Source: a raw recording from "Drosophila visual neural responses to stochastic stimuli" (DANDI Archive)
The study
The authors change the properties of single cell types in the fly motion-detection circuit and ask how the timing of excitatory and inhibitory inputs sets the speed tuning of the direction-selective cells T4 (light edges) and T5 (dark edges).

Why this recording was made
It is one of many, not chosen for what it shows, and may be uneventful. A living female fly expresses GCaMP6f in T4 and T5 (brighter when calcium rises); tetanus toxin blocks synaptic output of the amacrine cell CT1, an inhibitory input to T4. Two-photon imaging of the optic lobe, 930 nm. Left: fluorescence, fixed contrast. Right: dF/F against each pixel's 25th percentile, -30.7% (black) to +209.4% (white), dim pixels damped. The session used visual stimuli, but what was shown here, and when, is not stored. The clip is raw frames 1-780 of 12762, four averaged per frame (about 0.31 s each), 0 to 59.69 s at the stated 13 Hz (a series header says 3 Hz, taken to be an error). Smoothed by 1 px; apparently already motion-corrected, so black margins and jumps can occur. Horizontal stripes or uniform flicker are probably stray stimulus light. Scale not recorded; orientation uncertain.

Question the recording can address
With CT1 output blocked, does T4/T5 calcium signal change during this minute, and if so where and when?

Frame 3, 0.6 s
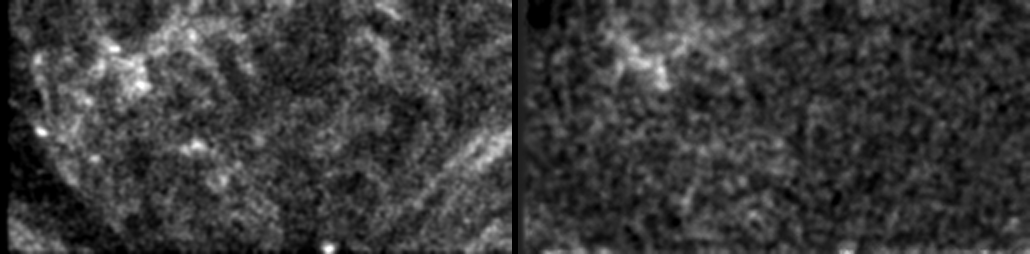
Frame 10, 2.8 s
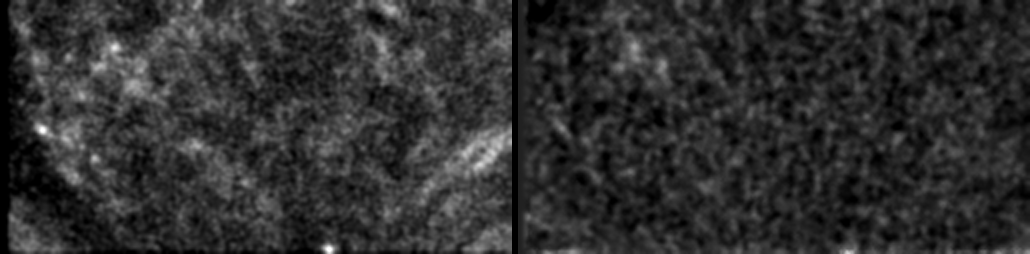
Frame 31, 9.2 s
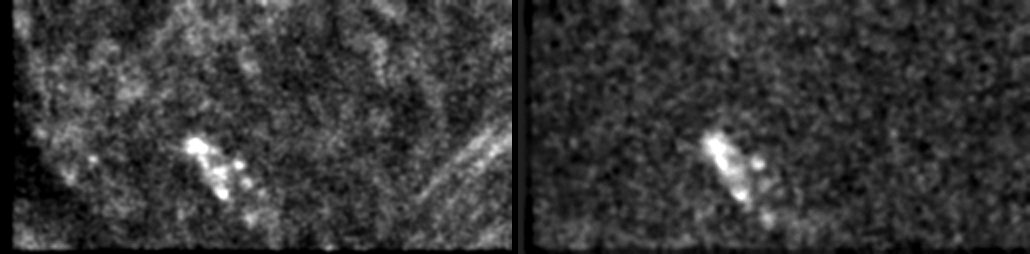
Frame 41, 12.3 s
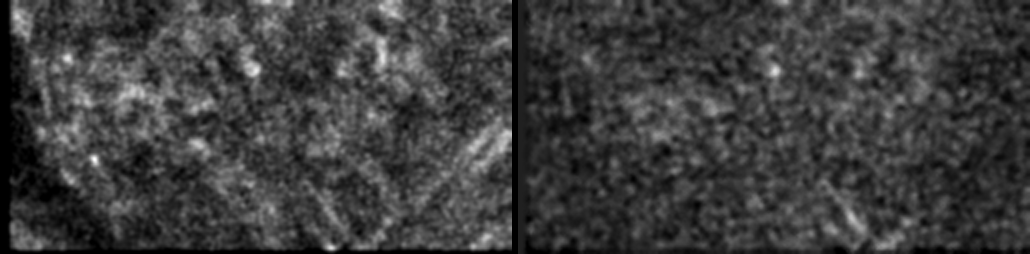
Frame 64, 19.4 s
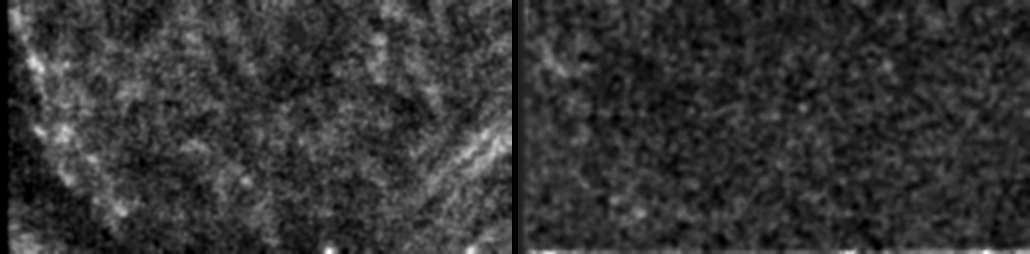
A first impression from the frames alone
Most of the local activity sequence, not only two sites, seems to repeat after about 24 to 25 s, with clear omissions. Seen across notes and sheets: strip at 9.2 and 33.8 s; far-side groups at 12.0 s and a faint far-side row at 37.2 s; lower straight processes at 12.3 and 37.5 s; thin row at 20.9 and 45.2 s and at 24.6 and 48.6 s; neurite with clusters at 30.2 and 54.5-54.8 s. The order of sites is largely kept, which suggests a repeated stimulus segment reading out fixed retinotopic positions. The omissions are as interesting: one cycle before 30.2 s (about 5.7 s) the band shows no clusters or neurite, the 14.8 s patch has no clear partner near 39.1 s, and the 55.7 s patch has none near 31.2 s. Responses may be gated by fly state, the cycle may contain differing stimuli, or some matches may be chance, because many sites fire in one minute.

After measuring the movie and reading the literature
Some fly motion-cell sites repeat after 24 seconds
In one fly with an inhibitory cell blocked, three to four of six claimed local flashes of motion-sensing neurites come back in the same place about 24 seconds later, the same period as a brightening and dimming of the background seen in step in four of five other flies' recordings, which points to an ordinary repeating test stimulus.

What cannot be settled comes first: the stimulus log is missing, only 780 of 12762 raw frames are available, and the test for mirrored order was negative in this movie. The cause is therefore inferred.

T4 and T5 neurites signal moving light and dark edges and form a map of the visual field. The reader saw most local activity return after 24-25 s. Of the six pairs listed, three hold cleanly (deep strip, and the thin row twice), one with a qualification, one is ambiguous and one fails. The strip at 9.2 and 33.8 s matches with r=0.86. The bright neurite with clusters does recur at 54.8 s, but resembles its 44.3 s firing more. A further upper patch recurs at 1.5 and 25.8 s. The frame-wide correlation ridge at 24.0-24.9 s comes from the left part of the field. It is clear at the named lag (p 0.003-0.007) but weak when the lag is left free (p 0.02-0.40 across nulls), and adding four or five light regressors takes it out of first place. The local pairs survive that regression.

Could processing make this? Frame averaging, smoothing and registration cannot place the same beaded shape 24 s apart, and strip and row match in unregistered pixels. The one-minute excerpt is the real limit: it holds barely two cycles.

Why 24 s? Background light alternates with that period, in step in main and four of five other flies. In three of five, activity crosses the map, repeats in the same order after 12 s and runs in reverse after 24 s: 18 of 18 pair signs. The other CT1-block fly and the no-target control do not show it. The simplest inference is alternating light and dark edges sweeping one way and then back, with a full cycle of 48 s. A 24 s gap then links same-polarity edges moving in opposite directions, not an identical segment as the reader proposed. The strip firing as light rises and the row as it falls fit this.

Several measurements do not fit. The strip and patch fail to return at 48 s, the patch does not follow edge polarity, and the neurite keeps no 24 s rhythm. Omissions are real; the early one may precede the first sweep.

The source paper could not be opened. In PMC13211874, T4/T5 recordings always begin with ON and OFF edges in four directions. Most probably this is an ordinary probe response. It helps recover lost stimulus timing, and says nothing about CT1.

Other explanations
1. Exact replay of one 24 s segment (reader's version): for it, lags of 78-80 frames at strip, row and patch, and no mirroring in main. Against it, 3 of 5 other flies on the same light schedule show reversed order at 24 s. About 0.15.
2. Chance among sparse sites: for it, any-lag p of 0.09-0.40 in cluster nulls, unpaired events, 15 of 21 same-site recurrences outside 76-83 frames. Against it, strip, row and patch match better than any unrelated window, and the lag equals an independently measured light cycle. About 0.2.
3. Stray light, motion or processing: compact beaded events survive light regression and appear in unregistered pixels; shifts are at most 0.75 px. The weak frame-wide ridge may include a light part, since four or five light regressors removed it from the top. About 0.05 for the matched events, about 0.2 that it contributes to the ridge.
4. Spontaneous or state-gated firing of the neurite with clusters: gaps 46 and 34 frames. No behaviour record. About 0.4 for that element only.
5. CT1 block as cause: untested; one fly shows this ridge, the two other CT1-block flies do not. Not supported.
Omissions: the missing neurite at 5.7 s precedes the first light rise (inference). Response failure, direction preference and fly state cannot be separated for the rest.

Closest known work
Nearest opened: PMC13211874 (passages). It states that T4/T5 recordings always started with ON and OFF edges moving in four directions, at 20 deg/s, for automatic ROI selection. Same: cells, edge probe at the start, two-photon GCaMP6f. Differs: another study with C2/C3 silencing; nothing on a 24 s sequence. Left as new: only the inferred timing of the unrecorded stimulus in this dataset.
PMC8371135 (opened, passages): CT1, Tm9 and Tm2 carry ON information to T5. Same circuit; no repeat sequence in the passages read.
PMC5047565 (opened, passages): suggests T4/T5 axon preference may follow retinotopy. No repeat sequence in the passages read.
PMC5582866 (not opened; search opening only): local directional tuning of T4/T5.

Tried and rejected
Far-side pair (failed); 48 s return of strip and patch (absent); mirrored order in main (not shown), and around single event pairs forward and reverse were equal within 0.02; light regression with many regressors (ridge no longer top). other3 is unsuitable for a ridge test: block-like correlations, registration shifts at the 5 px limit. A cropping error voided the far-site part of; redone in a check. The first draft said 48 s was the best lag in four flies; it is three in each analysis. Searches did not return the source laboratory's own probe-stimulus papers.

